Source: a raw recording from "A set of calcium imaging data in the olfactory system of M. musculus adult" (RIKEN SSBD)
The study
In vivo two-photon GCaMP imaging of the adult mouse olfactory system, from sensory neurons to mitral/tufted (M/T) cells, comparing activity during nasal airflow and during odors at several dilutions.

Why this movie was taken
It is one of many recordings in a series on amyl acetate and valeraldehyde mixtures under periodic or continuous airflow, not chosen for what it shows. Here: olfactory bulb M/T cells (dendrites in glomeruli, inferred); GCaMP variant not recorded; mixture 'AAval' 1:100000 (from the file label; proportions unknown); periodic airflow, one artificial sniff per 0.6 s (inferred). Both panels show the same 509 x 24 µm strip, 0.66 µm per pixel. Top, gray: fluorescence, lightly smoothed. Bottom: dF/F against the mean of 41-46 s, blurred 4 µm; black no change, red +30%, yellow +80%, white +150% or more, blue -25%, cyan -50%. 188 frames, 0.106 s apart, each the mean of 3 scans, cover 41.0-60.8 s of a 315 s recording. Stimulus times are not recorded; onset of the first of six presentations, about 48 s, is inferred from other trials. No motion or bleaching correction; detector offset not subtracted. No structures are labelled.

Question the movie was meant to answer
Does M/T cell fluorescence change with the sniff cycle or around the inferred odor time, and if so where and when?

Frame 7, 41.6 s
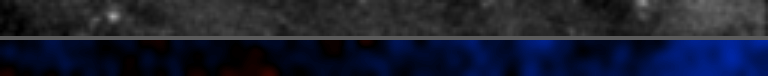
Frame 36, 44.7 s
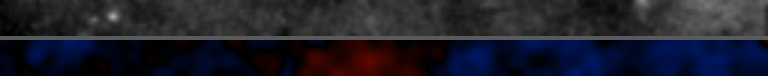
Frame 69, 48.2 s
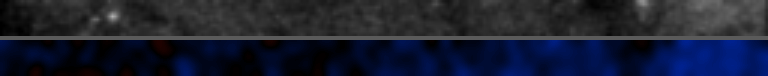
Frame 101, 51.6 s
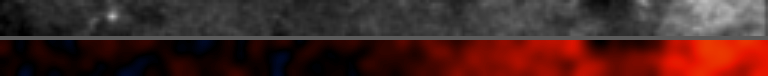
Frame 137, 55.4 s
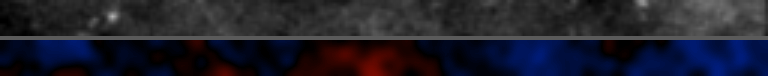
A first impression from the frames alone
Late-starting, early-ending odor response in a region with almost no airflow rhythm. Seen: at 48.8 s the far end and its neighbour are already rising while this region is at or slightly below its mean. It is strongly raised at 49.5 s, about half as high at 50.0 s, and at or below its mean by 50.5 s, when the far end is still well above baseline. The notes put the lag at 0.11-0.16 s. The far end's second odor peak is as large as its first (109 then 113%), while this region drops from about 115 to 60%. Inference: a less sensitive receptor would explain both the late start and early end, because odor would cross its threshold later and fall below it sooner. Delayed feedback inhibition would explain the early end better than the late start. Weak airflow drive in the same region fits lower sensory excitability.

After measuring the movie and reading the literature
One smell-brain patch answers odor slightly late
In one strip of mouse olfactory bulb, a glomerulus-sized patch starts its odor response about a tenth of a second after its neighbours in four of four recordings and stays silent during the weak later activity that the neighbours show; a sensitivity threshold alone does not reproduce this timing, but the cause was not tested.

Not run, because the files do not allow it: dilution series, blanks, later presentations, and imaging of sensory terminals in this glomerulus. The mechanism is therefore untested.

What is seen: in one strip of olfactory bulb, a glomerulus-sized patch (110-185 µm) begins its odor response 0.16, 0.11, 0.11 and 0.14 s after its neighbours in 4 of 4 movies, one presentation each, presumably one animal. The two neighbouring areas share zero lag in 4 of 4. The lag appears in both panels and steps at a boundary, and simulated three-scan averaging shifts it by at most about 0.01 s, so projection or averaging did not create it. The excerpt does limit it to the first presentation. Before odor the patch carries a 1.2% airflow ripple against 10% at the far end.

The early end needs narrowing. The patch's fall after the second pulse is slightly later, not earlier, than the far end's in 4 of 4 movies. What it lacks is the residual activity afterwards: -0.8% against +37% from 1.2 to 2.4 s in the main movie.

The first reader proposed one cause, a less sensitive receptor. Threshold alone is the weaker account. Predicting the patch from the far end, any instantaneous monotone map leaves R2 at 0.57-0.80, and adding about 0.1 s of delay raises it to 0.80-0.99. Delay plus threshold beats threshold in 12 of 12 movie-to-movie transfers. A more generous calcium model gives threshold alone 0.75-0.87 and delay plus threshold 0.96-0.99. Delay alone is enough under continuous flow but not under periodic flow, so the set as a whole wants both.

Evidence against my reading: that last model was fitted in-sample with thresholds that differ between airflow modes. Rises lag more than falls, which favours a threshold over a fixed delay. The ripple lag, about 0.07 s, rests on a ripple barely above noise. The far end is only a proxy for odor.

The second response is halved in 2 of 2 periodic movies but nearly full in 2 of 2 continuous ones. I first thought this required adaptation or inhibition; delay plus threshold with slow decay can also give it, as could a different odor supply.

Different onset latencies and durations between glomeruli are well documented; the nearest paper opened is PMC8059884. What may be left is the airflow contrast within one glomerulus, and the likely source paper (Iwata et al. 2017), which could not be opened, may already show it. This is a clean, repeatable case of a known kind. Sensory-terminal imaging under both airflow modes across dilutions, with valve timing recorded, would decide between the accounts.

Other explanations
A. Receptor threshold alone (first reader), about 20%. For: no residual response, weak airflow drive, rises lag more than falls, and a threshold on drive with slower decay reaches R2 0.75-0.87. Against: beaten by delay plus threshold in 4 of 4 movies and 12 of 12 transfers. The far end is only a stand-in for odor concentration, and its odor may arrive differently, so this is not excluded. The decisive dilution test cannot be run here.
B. Inhibition or adaptation, about 10% as main cause. For: second response halved in 2 of 2 periodic movies. Against: nearly full second response in 2 of 2 continuous movies; no clear undershoot (-1.6 to +1.2%); delay plus threshold with slow decay also fits the periodic movies, so it is not required. Sensory-terminal test cannot be run.
C. Slower odor transport to these receptors, or a later-arriving mixture component, about 10%; a possible origin of the delay itself. Not testable.
D. Neighbours driven early by a valve flow change, under 5%. Their response is about ten times their airflow ripple, but no blank trial exists.
E. Imaging, averaging or display artefact, under 1%: a step at a structure boundary, in two panels, with zero lag in the control region.
F. Optical bleed from neighbours: rejected, as it would have zero lag.

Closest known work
Nearest: PMC8059884 (passages read): glutamate imaging on M/T dendrites; one odor gives different onset latencies and durations in different glomeruli, and successive inhalations adapt, facilitate or suppress. Left as new: only the periodic-versus-continuous contrast in one glomerulus, which I did not see in the passages read.
PMC6597857 (passages read): M/T GCaMP under artificial inhalation, diverse latency and duration; differs in using single inhalations at 0.25 Hz.
PMC12236928 (preprint, passages read): earlier glomeruli respond more strongly. Differs: the late region here is larger than the early 290-400 µm neighbour, in 4 of 4 movies.
PMC7378796 (passages read): sniff-locking without odor.
PMC3027679, PMC9352350 (abstract openings only): flow rate reshapes bulbar response; glomeruli differ in sensitivity.

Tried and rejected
Lag from small amplitude or indicator nonlinearity: rejected, the smaller neighbour has zero lag in 4 of 4 movies. Frame averaging: at most about 0.011 s. Far-end saturation as the whole reason threshold fails: rejected for instantaneous maps by the isotonic test. A hidden second peak in part of the region: absent in all three thirds of movie 26. My earlier reading that adaptation or inhibition is needed under periodic flow: withdrawn after a check. My earlier use of the ripple lag as evidence for a fixed delay: downgraded after a check. Far end and neighbour correlate at 0.99 or more during odor, so they count as one reference. Gray-panel amplitudes were not used, because its black level inflates them. A check's automatic trough and second-peak values for some continuous traces picked the wrong event; a check replaces them.

